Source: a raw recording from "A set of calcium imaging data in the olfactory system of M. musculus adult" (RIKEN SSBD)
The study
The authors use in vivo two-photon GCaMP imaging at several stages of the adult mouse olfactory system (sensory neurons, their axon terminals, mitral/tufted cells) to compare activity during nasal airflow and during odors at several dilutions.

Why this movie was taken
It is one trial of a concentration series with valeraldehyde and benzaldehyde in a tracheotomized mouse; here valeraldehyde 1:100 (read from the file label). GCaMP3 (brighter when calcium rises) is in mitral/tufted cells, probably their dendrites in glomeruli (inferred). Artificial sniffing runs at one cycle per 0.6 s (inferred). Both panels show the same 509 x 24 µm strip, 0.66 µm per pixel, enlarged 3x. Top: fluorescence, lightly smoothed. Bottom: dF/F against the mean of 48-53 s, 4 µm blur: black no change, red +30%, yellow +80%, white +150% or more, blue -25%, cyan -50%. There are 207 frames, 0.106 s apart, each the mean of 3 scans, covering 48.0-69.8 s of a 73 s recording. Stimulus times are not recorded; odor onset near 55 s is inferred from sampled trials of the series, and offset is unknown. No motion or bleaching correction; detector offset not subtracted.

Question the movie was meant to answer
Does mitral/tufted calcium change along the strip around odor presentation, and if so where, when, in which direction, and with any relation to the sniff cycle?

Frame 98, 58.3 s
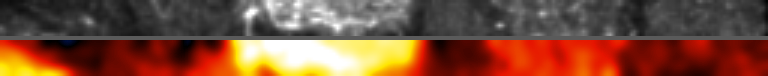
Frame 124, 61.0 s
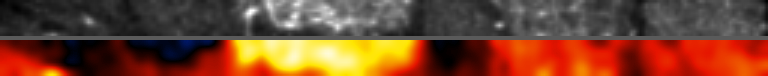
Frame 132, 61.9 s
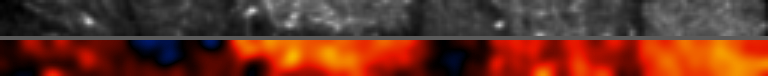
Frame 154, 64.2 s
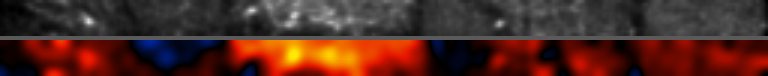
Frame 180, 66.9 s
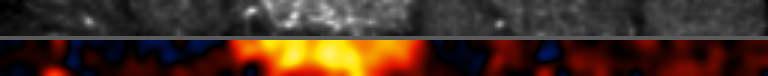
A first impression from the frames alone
A whole territory steps up just as odor-driven territories step down. Seen: it goes from about +20% at its 60.8 s trough to about +50% at 61.6-62.0 s, well beyond its previous pulse size, while the neighbour's troughs fall and the edge patch collapses. It then fades over seconds with sniff pulses still visible. Established: some mitral/tufted cells prefer falling concentration. Inference: an off response, or release from lateral inhibition supplied by the active glomeruli. A third possibility is that falling concentration passes through this territory's own best range.

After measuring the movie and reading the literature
One olfactory territory brightens when the odor ends
In one trial with a strong odor, one patch of the mouse olfactory bulb stayed silent when the odor began, crept up slowly, and reached its largest activity just as the odor signal elsewhere dropped; the same patch did not do this in the four other trials opened.

What cannot be tested comes first. This is one trial with one odor duration, no valve record and no repeat among the movies opened. The simple version of the proposed mechanism failed: in strong benzaldehyde the central territory falls more than twice as far at offset, and R falls with it.

The event itself is secure. Each territory on the strip is probably one glomerulus filled with mitral/tufted dendrites (inferred). When strong valeraldehyde arrives, the six other territories measured rise and R, at the right end, does not (0.001). R creeps to about +23% per sniff cycle. At 61.3 s it steps to +49% within two cycles, then fades over about 2 s. The step, +0.263, is over three times the largest rise of the same length in quiet parts of the trace (+0.082). Every pixel of R rises, the dark gap does not, drift is about 0.1 pixel or less, and an airflow-driven territory is unchanged. Half-rise falls within one frame of the edge patch's half-fall, and odor-driven territories drop at about that time in all five trials, so offset is the likely trigger. One correction: the adjacent territory E rises slightly; those that fall lie farther away.

The step appears in 0 of the other 4 trials. In all four, however, R does respond early, even to valeraldehyde 81-fold weaker. Only strong valeraldehyde leaves it silent at onset and active at the end. That inverted dose relation is the best evidence that R is held down and then released (about 50%). It is inferred from a missing response, because R shows no dip below baseline. The rival, that clearing odor passes through R's preferred range, has about 33%; R is small at 1:8100, but the dilutions between were not available. The two may be one process. I dropped an argument from sniff phase: the shift after offset is 60-75 degrees against a fixed reference but about 20 against a territory measured in the same windows.

OFF responses are known. PMC3578271 found them in 2% of glomerular regions, with duration controls in cells and rebound from inhibition; PMC4219419 in some mitral cells; PMC6397952 describes M/T cells that signal decrements; PMC11908152 finds non-monotonic M/T glomeruli common. What is left is a single example joining dose inversion to an offset step. The source paper could not be read. Repeats, intermediate dilutions and varied odor duration would decide.

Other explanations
1. Falling concentration passing through R's best range during clearance (non-monotonic glomerulus): about 33%. For: the dose-inverted onset; the 2 s transient. Against: R reaches only 0.06-0.08 at 1:8100. Not tested: 1:300 to 1:2700 could give 0.5. It overlaps with release, because the same suppression may cause the non-monotonic curve.

2. Relief of R's own receptor-neuron saturation or depolarization block: about 7%. Against: B and D peak early, collapse during the odor and show no rebound at offset (-0.053, -0.039), whereas R has no early transient.

3. Slow ON response or state change that happens to fall at 61.3 s: about 6%. One trial and one duration cannot exclude it. Against: step over three times the largest quiet-period rise, and half-rise within one frame of the edge half-fall.

4. Motion, focus, gain, airflow step, or glow from a neighbour: about 3% together. Drift about 0.1 pixel or less, gap flat, opposite signs in other territories, A flat. Slow axial drift cannot be fully excluded without a second channel, but would not give a 0.6 s step confined to R.

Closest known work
NEAREST: PMC3578271 (opened). Mouse glomerular layer, two-photon calcium: 2% of 91 responding glomerular regions and 3% of responding juxtaglomerular cells gave OFF responses at high concentration; three odor durations showed offset locking for OFF cells; 4 of 7 odor-inhibited cells rebounded after offset. Same: rare offset rise, including at glomerular scale. Differs: synthetic dyes and juxtaglomerular cells, not mitral/tufted-specific GCaMP. Left as new: only that one territory shows an absent onset response, a slow climb and an offset step at high dose, but a prompt small response to the same odor 81-fold weaker.

PMC4219419 (opened): occasional off responses in mitral cells, none in almost 1000 external tufted cell-odor pairs. Cell bodies.

PMC6397952 (opened): some M/T cells signal concentration decrements; mechanism left open. Spikes.

PMC11908152 (opened): nearly half of M/T glomeruli increase then decrease with concentration, attributed to interglomerular inhibition; passages read do not treat offset.

PMC3610170 (opened): apparent offset responses in awake mice may follow sniff bursts; artificial sniffing (inferred) argues against that here.

PMC8059884, PMC4672005, PMC8275716: opened; no matching step in the passages read.

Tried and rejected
Motion or focus, airflow step, spill of light and duplicated frames: none explains it. 'C falls, so R rises': contradicted by benzaldehyde 1:100. 'The adjacent territory falls': not so, E rises by 0.043. Phase change as evidence for release: used in my first draft, withdrawn because its size depends on the reference. Averaging 3 scans into 0.106 s, the 4 µm blur and the 48-53 s baseline cannot create a 0.6 s step confined to one territory: the blur is far narrower than R, and the grey panel shows it without the baseline. The excerpt ends at 69.8 s, which does not affect the step. Further valeraldehyde dilution: not in the list. Last paper search: nothing relevant.

